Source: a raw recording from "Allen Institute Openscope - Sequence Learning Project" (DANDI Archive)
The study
Head-fixed mice on a running wheel passively watch three 2 s natural movie clips (A, B, C) while two-photon microscopy images four visual cortical areas at two depths each. Random-order sessions come before and after training on the fixed sequence A-B-C. The study asks whether cortical neurons come to predict a learned sequence, and whether this is common to several areas.

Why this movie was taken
It is one recording of many, not chosen for its content, from a random-order session after three recorded training sessions, 45 min in. Awake female mouse 687158, 133 days old, Cux2-CreERT2;Camk2a-tTA;Ai93(TITL-GCaMP6f); V1, 174 µm deep. GCaMP6f in upper-layer excitatory neurons brightens when a cell fires. Left: fluorescence, fixed contrast. Right: same field as dF/F against each pixel's clip median, 0% black to +45% white; flickering speckle is noise, and steady brightness is removed. Single plane, 142 frames over 59.32 s (about 0.42 s apart), each averaging 4 raw frames; motion-corrected by the authors, cropped, shrunk, smoothed. Pixel 1.2 µm. Running speed 0 throughout. Onsets (s): grey 0.8, 14.8, 18.8, 24.8-30.8 (four in a row), 36.8, 38.8, 48.8; A 8.8, 12.8, 20.8, 34.8, 46.8, 54.8; B 2.8, 32.8, 40.8, 52.8, 58.8; C at start, then 4.8, 6.8, 10.8, 16.8, 22.8, 42.8, 44.8, 50.8, 56.8.

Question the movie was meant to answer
Does fluorescence in this field change over the minute, where, and does any change relate to the clips or grey screen?

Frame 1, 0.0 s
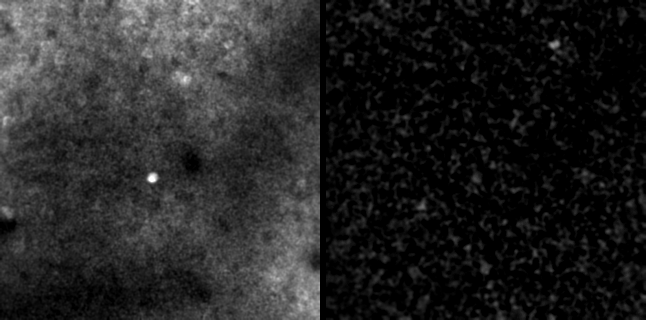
Layer 2/3 of V1 is sparsely active as the clip opens on movie C, with the mouse awake and still. Excitatory neurons here receive visual drive from layer 4, recurrent input from neighbours and feedback from higher areas. Spikes open voltage-gated calcium channels, and GCaMP6f binds the calcium that enters. It brightens within tens to hundreds of milliseconds and decays over several hundred, so a brief burst should span only one or two of these frames.

Raw fluorescence is mostly diffuse neuropil, the mesh of labelled dendrites and axons, with a few faint somata. The dark round gap near the centre and the dark patches at the margins are probably blood vessels, which lack indicator and absorb light. One compact body near the centre is very bright but barely above its own median, so its brightness is mostly standing signal. It may be a cell with high calcium or excess indicator.

The clearest dF/F signal is a small spot in the upper part of the field, over a faint soma-like body, probably a neuron that has just fired. One frame cannot tie it to C. Random order lets the experiment ask whether trained neurons respond to the clips themselves or carry expectations of A-B-C; repeated presentations will test any link here.

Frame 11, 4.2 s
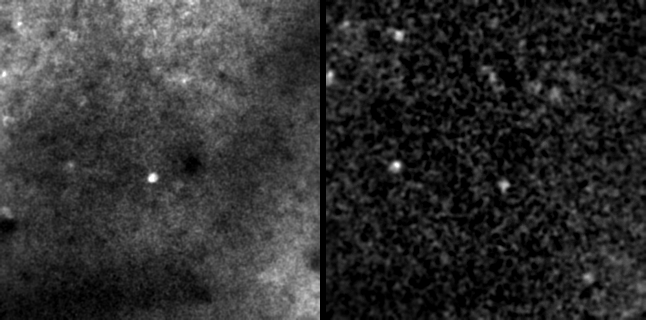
A few neurons at a time fire brief bursts, and the active set changes. As C gives way to grey, one cell below the centre lights up as a ring, as expected when GCaMP6f fills the cytoplasm but not the nucleus. It is dark by 1.3 s. At 2.1 s, well into grey, several separated bodies are strongly bright, and a much smaller point is perhaps a dendrite; one of these bodies and the point were already bright at 1.7 s. All have faded by 2.9 s, matching brief calcium entry followed by clearance.

The first moments of B are quiet, then about 1.4 s in a mostly different scattered group brightens moderately. A lower-right spot may be the same cell as at 2.1 s, or a neighbour. Later scenes in B could drive these cells, but the grey burst shows that activity also occurs without a clip, through spontaneous recurrent input or delayed responses to C's offset.

Diffuse dF/F also rises at 0.8, 2.1 and 4.2 s, possibly from shared neuropil input. An upper soma that was brighter in grey dims gradually through B, as when its firing stops and calcium clears. The field does not shift and its fine texture is unchanged at 4.2 s, so movement is not needed to explain either change.

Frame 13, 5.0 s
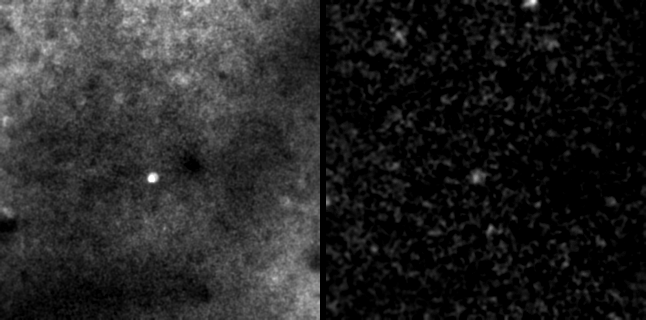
A small group of upper-layer neurons fires near the end of B, then mostly falls quiet as C begins. Two cells already active on the left at 4.2 s brighten further at 4.6 s, so their spiking probably continued. A cell near the right margin and a ring-shaped soma at lower left join them, while the previously active cells right of centre and at lower right have faded. This staggered recruitment would fit cells tuned to different moments of B, but one presentation cannot separate that from spontaneous firing.

By 5.0 s most of these signals have almost gone and diffuse dF/F has fallen, consistent with calcium clearance and less shared neuropil input; nothing in the field's position points to movement. A cell at the top edge is still rising, but it began before C. The very bright central body now sits modestly above its median, so its signal is not wholly static.

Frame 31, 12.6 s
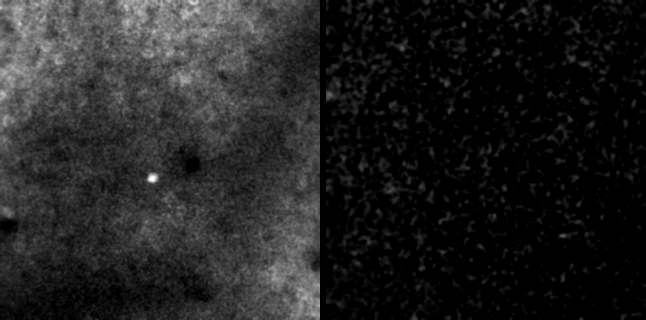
Some upper-layer neurons now fire at the same point of successive Cs, although most active cells change. A cell left of the centre saturates dF/F at 5.9 s, 1.1 s into C, and brightens again, more weakly, at 8.0 s, 1.2 s into the next C. A cell low in the field flares over 5.9-6.3 s, strongly enough to show in raw fluorescence, so it probably fired several spikes; it too returns weakly at 8.0 s. This would fit neurons tuned to a scene about a second into C, firing with variable strength. The link is loose: the left cell is silent in the third C, where the low cell shows only a trace at 12.2 s, and the low cell also fires at 10.1 s in A.

During A, a ring-shaped soma in the upper field fires at 9.7 s, 0.9 s in, and is nearly dark by 10.1 s. A cell near the left edge is bright at 8.8 s, at the switch and too early for A to have caused it, and again at 10.1 s, when another at the right margin joins it.

Diffuse dF/F also differs near C's end: raised at 8.8 s, low at 12.6 s, so fluctuating network state probably contributes. The central body returns to near its median.

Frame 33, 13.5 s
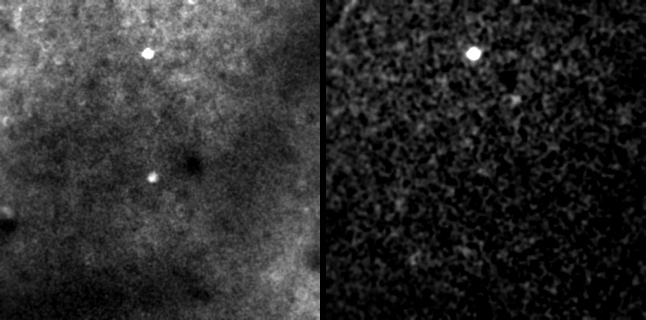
The ring-shaped upper-field neuron that fired 0.9 s into the previous A fires again, far more strongly, at a similar point of this A. Between 13.0 and 13.5 s, about 0.7 s into A, its dF/F goes from nothing detectable to saturation, and in raw fluorescence it becomes as bright as the central body. A high-frequency spike burst could admit enough calcium to do this, and an early scene in A could have driven it both times, though two presentations are thin evidence. Its soma looks filled rather than ring-shaped because the signal is saturated.

Brain movement is an unlikely cause. The field does not shift, its fine texture is unchanged, and the flare sits exactly on the soma seen at 9.7 s. A patch to its lower right, itself a neuron, looks dark here only because the neuropil around it has brightened; it is as dim as it has been for several seconds. The diffuse rise itself probably reflects shared neuropil input early in A.

A weaker cell to the lower right is already active at 13.0 s, just after A begins, and remains so.

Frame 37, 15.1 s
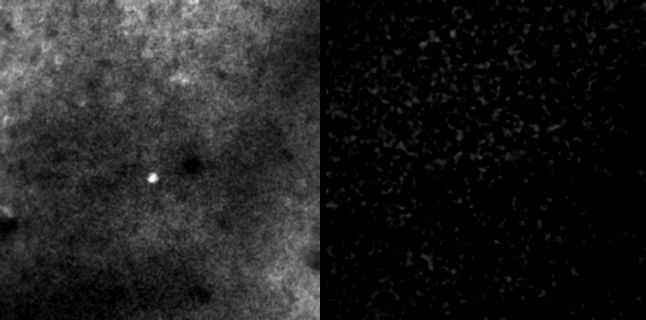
Upper-layer firing thins out during late A, and the field falls quiet as grey begins. The upper cell that fired early in A fades stepwise, from a raw rise of about 56% at 13.5 s to 38% at 13.9 s, 12% at 14.3 s and nothing at 14.7 s. That is the course expected of calcium clearance after a burst, and a plane slipping and returning would not produce it. The dim neuron to its lower right brightens briefly at 13.9 s and falls again by 14.3 s, probably a short burst of its own.

At 14.3 s, about 1.5 s into A, a cell below and right of the centre flares strongly with a fainter neighbour, and has nearly gone by 14.7 s. This fits a short spike burst. Near the same point in the previous A, at 10.1 s, other cells were active.

Diffuse dF/F is already falling at 14.7 s, around the switch, and lies mostly below median at 15.1 s. Lost visual drive may contribute, but it rose during the first grey, so network state could also explain it.

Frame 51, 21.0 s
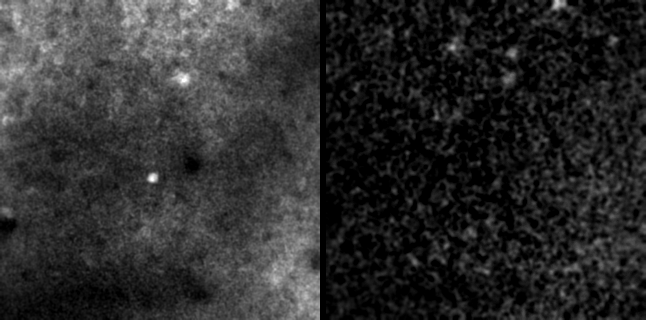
An upper-field neuron becomes strongly active during grey, so C, which starts at 16.8 s, cannot have triggered it. By 16.0 s its soma saturates dF/F, with a thin process, probably a dendrite, beside it. It is still saturated at 17.2 s, then declines gradually to a weak signal at 20.2-21.0 s. That outlasts ordinary GCaMP6f decay after one burst, suggesting repeated spiking or slow calcium clearance. A lower-left cell also saturates in grey, at 16.4 s.

C brings back the two cells that fired together in earlier Cs. The one left of the centre brightens at 17.7 s and, with the low cell, saturates at 18.1 s, 1.3 s in; both fade by 18.9 s. Recurrence about a second into C makes a scene-driven response more credible for both, despite the low cell's firing in A. At 18.5 s three upper-field cells flare as well, one of them the ring-shaped cell that fired early in both As. So that cell is not exclusive to A.

Diffuse dF/F is low at 16.0 s, raised during C, then lower in grey and up again at 21.0 s, 0.2 s into A. Shared visual drive to the neuropil fits here, but the earlier rise in grey does not. Bright tissue changes far more than dark tissue, which argues against screen light simply adding to the image.

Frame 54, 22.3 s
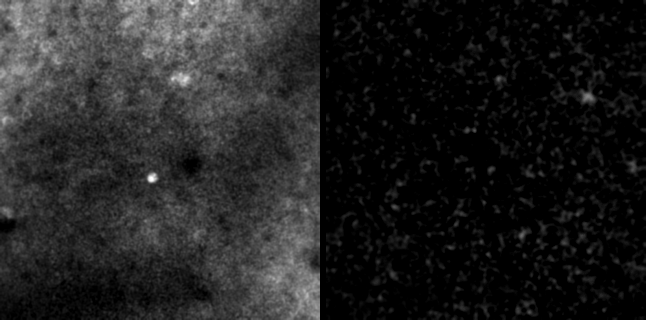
The ring-shaped upper-field neuron that fired early in both previous As fires again, more weakly, at 21.5 s, 0.7 s into this A. Three presentations in a row now place its firing 0.7-0.9 s after A begins, so an early scene in A probably drives it, with strength that varies from trial to trial. Mouse V1 neurons in other recordings answer repeated movies with brief, well-timed episodes of variable size (PMC8397750).

Other upper-field activity is weak and brief. A cell to its right, already faintly active at 21.0 s, is still active at 21.5 s; one at the top edge has faded by then, and by 21.9 s both neighbours are dark. At 22.3 s a different neuron brightens toward the upper right. Some responses of the previous A are not repeated: at 1.5 s in, only a near-noise spot appears below and right of the centre, where a cell flared strongly at 14.3 s.

Diffuse dF/F is highest just after A begins and falls steadily through it, as it did late in the previous A, so a sustained clip-driven rise is unlikely. Adapting visual input, scene brightness or network state could each contribute.

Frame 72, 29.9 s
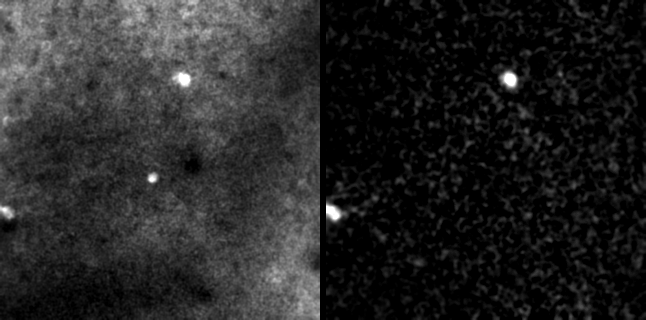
The strongest firing here arises during prolonged grey, so this circuit does not need a changing scene to be active. At 22.7 s, as A ends, the upper neuron that fired in grey at 16.0 s brightens sharply and then fades. At 23.6 s, 0.8 s into C, at least four neurons brighten in the upper and left field, two saturating. At 24.0 s, 1.2 s in, the cell left of the centre that fired in earlier Cs saturates again, strengthening its link to C. By 24.8 s these signals have largely faded, consistent with brief spiking.

Grey then starts quietly. At 26.1 s dF/F is almost uniformly low, but by 27.3 s the neuropil brightens toward the right without any strong somatic flare. At 28.6 s the upper neuron saturates along its soma and a thin process, probably a dendrite. A cell just above and left of it fires with it and saturates at 29.0 s. At 29.9 s the upper neuron is still bright, and a cell beside the left-edge vessel has joined it.

C ended 3.8 s before the 28.6 s burst, making a simple offset response unlikely. Recurrent or feedback input is more plausible. The diffuse rise came under a constant screen, so an internal input to the neuropil is probable there too.

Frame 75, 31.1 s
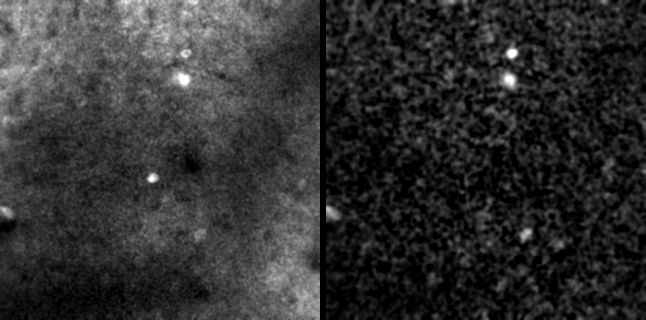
Upper-layer neurons keep firing without a clip: the screen has been grey for over 6 s and B does not start until 32.8 s. The upper neuron stays saturated through 30.7 s and is only slightly weaker at 31.1 s, about 2.5 s after its 28.6 s burst. Repeated spiking is the likeliest reason. The cell beside the left-edge vessel instead fades steadily over these frames, as expected when firing slows or stops and calcium is cleared.

At 31.1 s two ring-shaped somata appear within one frame. One, just above the upper neuron, is strong; it was weakly active early in A at 21.0-21.5 s, so it fires with or without a clip. The other, below and right of the centre, is weaker and is not the cell that flared at 14.3 s, which lies about 20 µm away. The rings fit indicator-filled cytoplasm around a nucleus, and fine texture elsewhere is unchanged, so short spike bursts are the simplest reading.

Diffuse dF/F alternates from frame to frame under constant grey, so similar swings during clips are poor evidence of visual drive.

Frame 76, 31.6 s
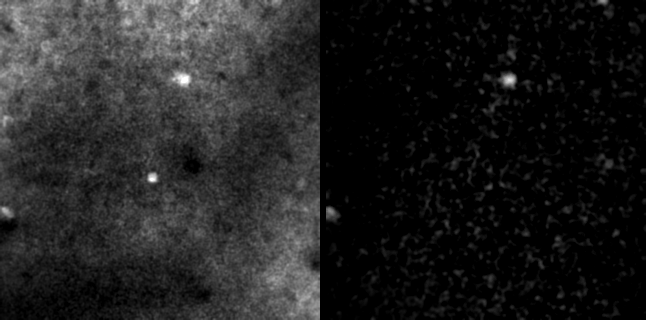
The field falls abruptly quiet under unchanged grey, still 1.2 s before B, so no clip change can explain the drop. Both ring-shaped somata that appeared at 31.1 s are lost within one frame: the one above the upper neuron keeps about a quarter of its signal, and the lower one is gone. That rate is ordinary for GCaMP6f after a short burst, since the early-A cell lost its signal about as fast between 13.9 and 14.3 s.

Diffuse dF/F drops at the same moment by about 6 percentage points across the field, most deeply in the upper left, where the neuropil falls below its median. The field does not shift sideways and its fine texture stays within its usual range, so nothing points to movement, though a small change in depth cannot be excluded. A shared fall in the activity of labelled dendrites and axons is the likelier cause, and it suggests that inputs across this patch wax and wane together.

The upper neuron dims but remains clearly active about 3 s after its burst began. The left-edge cell stays faintly active.

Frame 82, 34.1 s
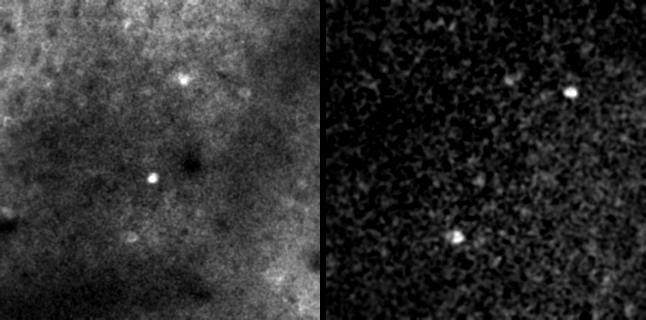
Layer 2/3 is quiet through the end of grey, then becomes active as B plays, with different neurons taking part from frame to frame. One lower-left cell flares at 32.0 s, still in grey, and is gone by 32.4 s. After B starts at 32.8 s, a few cells near the top and left brighten weakly at 33.2-33.7 s and fade. At 34.1 s two others, toward the upper right and below the centre, jump to strong dF/F, and both show as rings in raw fluorescence, as expected for spiking somata.

This timing resembles the first B, which also began quietly and recruited cells with a diffuse rise about 1.4 s in. A shared late scene could drive both, though I cannot confirm that the same cells respond. The neuropil brightens progressively from 33.2 s, mainly to the right; a rightward rise also occurred in grey at 27.3 s, so B need not be the cause.

The upper neuron fades gradually to a faint signal, consistent with its firing ending and calcium clearing.

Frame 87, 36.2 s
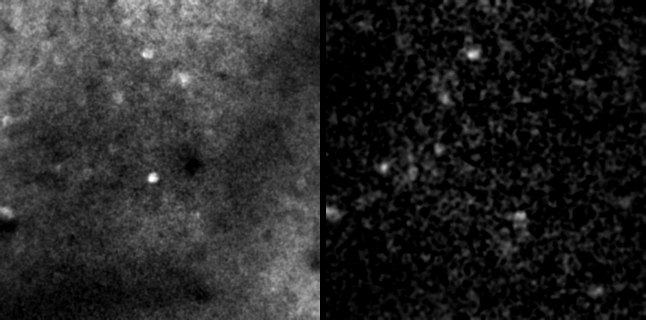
The cells that fired in B go quiet, and the neuron tied to early A fires its strongest burst yet. The lower B cell is almost gone by 34.5 s. The upper-right one stays bright then and breaks into faint patches by 34.9 s, as calcium clears.

At 35.3 s, 0.5 s into A, the ring-shaped cell above and left of the upper neuron saturates, with a thin process, probably a dendrite. The process vanishes by 35.8 s while the soma stays saturated, perhaps because thin dendrites clear calcium faster. By 36.2 s the soma has dropped to moderate. This same cell also fired 0.5-0.9 s into the As at 9.7, 13.5 and 21.5 s, so it has now responded to every A so far, with a variable number of spikes. The process and two-frame plateau confirm real spiking. A top-edge cell also saturates at 35.3 s, but was already rising at 34.9 s, possibly too early for A.

At 36.2 s several cells brighten moderately on the left. Another below and right of centre, 1.4 s into A, is probably the cell that flared 1.5 s into A at 14.3 s. It missed other As, so that recurrence is only tentative.

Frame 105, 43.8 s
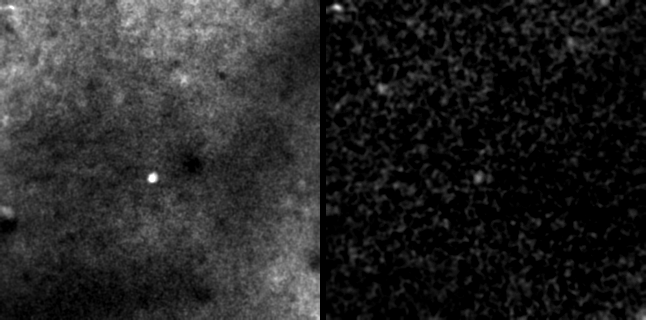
The very bright central body is a living neuron, and it fires massively just after the switch from A to grey. At 37.4 s, 0.6 s into grey, its soma saturates and dendrites light up, reaching furthest in several directions at 37.9 s, probably from a strong spike burst that invaded its dendritic tree. A separate lower-left soma, the one that flared in grey at 32.0 s, fires with it. The dendrites are lost by 38.7 s, as thin processes clear calcium faster, while the central soma stays saturated past 40.0 s and fades to a trace by 43.8 s. That slow decline suggests continued spiking, or heavy calcium buffering in an indicator-rich cell. One event cannot establish an offset response to A.

Late in B the upper-right cell that fired 1.3 s into the previous B fires again, at 42.1-42.5 s, 1.3-1.7 s in. The repeat at the same scene makes a response to B credible for this cell, though it was silent in the first B. Several others flare then too.

Diffuse dF/F is very low in early grey, rises on the right at 40.0 s, before B, and is high at 42.5 s. All three Bs have now shown a rise of about 3% after their first second, though its start in grey weakens the link. Early C is quieter.

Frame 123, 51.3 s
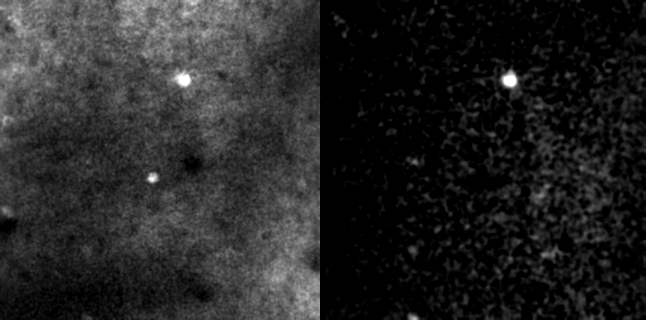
The neuron tied to early A fires strongly again at 47.5 s, 0.7 s into A, and so has responded to all five As so far. Its ring-shaped soma is clear, and the signal fades through 48.0 s to a trace by the grey switch. Recurrence this regular makes a response to an early scene in A the best-supported clip link yet. Other cells brighten toward the top and lower right, but one lower-right cell was already faintly active in late C. The two Cs before this A do not recruit the left cell seen in earlier Cs, so its response can fail.

At 50.1 s, in grey, a ring-shaped cell touching the upper neuron saturates; it lies about 20 µm from the ring seen at 31.1 s, so it is a different cell. By 50.5 s it has faded. The upper neuron already saturates at 50.9 s, with a thin process, within about 0.1 s of C's onset. That is too soon for visual drive, so this firing also began in grey. It stays saturated at 51.3 s.

The central cell does not refire after this A-to-grey switch, which weakens an offset response. Diffuse dF/F is raised through A, lowest in grey, then rises toward the right in early C; earlier swings under constant grey still prevent a firm visual link.

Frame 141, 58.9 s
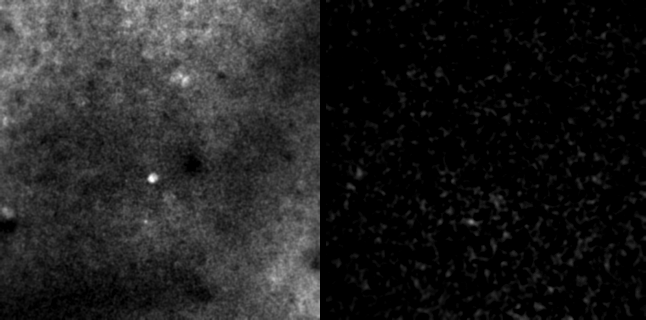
Layer 2/3 keeps firing sparsely, and neurons tied to B and C fire again on cue. The upper neuron dims through C and is nearly at baseline by 53.4-53.9 s, consistent with calcium clearing. At 53.9 s its neighbour to the right saturates, 1.1 s into B. At 54.3 s, 1.5 s in, the upper-right cell that fired late in the two previous Bs fires too. It lies over 40 µm from the first cell, so these are two neurons, and the second now has three B responses and none seen outside B.

At 55.1 s, 0.3 s into A, several cells near the top and the neuropil brighten together; GCaMP6f lag makes a late-B response possible. The early-A neuron shows at most a near-noise signal, so this A largely fails to drive it. At 56.4 s, late in A, diffuse dF/F is very low and one lower-left cell is clearly active.

In the next C the cell left of the centre flares strongly at 58.1 s, 1.3 s in, as in earlier Cs, though it missed the C before this one. Then B opens quietly. Responses are timed to scenes but vary in strength and sometimes fail, and strong bursts also occur in grey.

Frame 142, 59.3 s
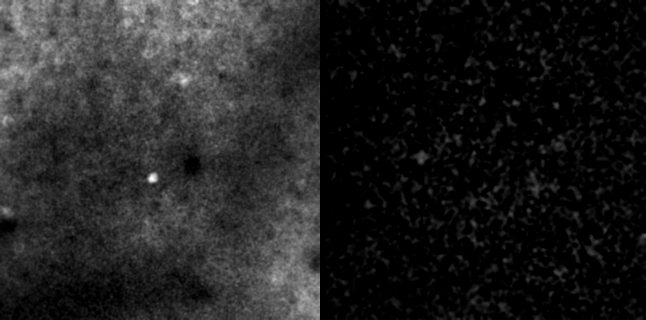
Layer 2/3 stays quiet 0.5 s into the last B, with no neuron firing strongly and dF/F close to the noise across the field. A tiny point below the centre, visible in both raw fluorescence and dF/F at 58.9 s, is gone by 59.3 s. It is too small for a soma and could be a brief calcium signal in a dendrite, or just noise. A faint, soma-sized patch appears to the left of the bright central cell, but one weak frame cannot establish spiking. The central cell itself stays near its median, so its raw brightness here is again standing signal.

This quiet opening resembles the first B and, more loosely, the one at 32.8 s, where only weak responses came early. It fits little drive from B's first scenes, although GCaMP6f lag and low network activity could also explain it. The clip ends before the later part of B, when earlier presentations recruited cells, so that tentative link goes untested here.

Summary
Layer 2/3 excitatory neurons of V1 combine visual drive with recurrent and feedback input, and GCaMP6f reports the calcium that enters as they spike. In this still, awake mouse a few scattered neurons fired at a time, mostly for one or two frames, and the active set kept changing. Within that change, three neurons kept time with a clip. One in the upper field fired early in A (9.7, 13.5, 21.5, 35.3 and 47.5 s), one at upper right late in B (34.1, 42.1-42.5 and 54.3 s), and one left of centre about a second into C (5.9, 8.0, 18.1, 24.0 and 58.1 s). Other strong firing ignored the clips. The "upper neuron" stayed bright for seconds from 16.0 and 28.6 s, both in grey, and fired again at 22.7 and 50.9 s. The central neuron, bright at rest, saturated along soma and dendrites at 37.4 s and took about 6 s to fade.

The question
Yes, fluorescence changes, in scattered somata, some processes (28.6, 37.4 s) and diffuse neuropil, and part of it follows the clips. The A cell fired 0.5-0.9 s into five of six As, failing in the last, and was otherwise clearly active only late in one C (18.5 s). The B cell fired 1.3-1.7 s into three of four complete Bs. The C cell fired in five of nine complete Cs. The A and B cells exceed what shuffling the clip order gives across all cells; the C cell alone does not. But in recordings of the same field one and seven days earlier, cells at all three positions again fired mainly in their own clip, at similar times: one day earlier in 3 of 5 As, 11 of 12 Bs and all 5 Cs. The earliest of these recordings preceded training, so training is not needed for these responses. They are sparse, well timed and variable in size, as reported for mouse V1 elsewhere (PMC8397750). Neuropil was slightly brighter in clips than in grey, mainly early in A and late in B, but it swung as widely under constant grey (26.1-31.6 s). The field did not shift sideways and its texture held steady, so nothing points to movement as the cause of these flares. This minute cannot show prediction.

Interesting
1. The upper neuron remains bright for seconds, starting in grey at 16.0 and 28.6 s. This could be persistent firing sustained by recurrent or feedback input, or slow calcium clearance. I am confident of the long signal, not of its cause. A similar long signal appears at this site, again in grey, seven days earlier. Targeted electrical recording with imaging would separate spiking from clearance; full-session traces would show whether grey favours it.

2. The central neuron combines a high, compact resting signal with a huge dendritic event at 37.4 s. It may be an indicator-rich cell with strong calcium buffering, or an unhealthy one. The same bright body is present one and seven days earlier, largely silent in both clips, so it has at least survived a week. A z-stack could show whether indicator fills its nucleus.

3. Neuropil brightness swings while the mouse is still, sometimes more on the right. Bright tissue changes far more than dark tissue, which argues against added screen light. Arousal-linked input could cause the swings; small changes in depth are not excluded. Pupil tracking, plus an activity-independent fluorophore imaged simultaneously, would separate them.

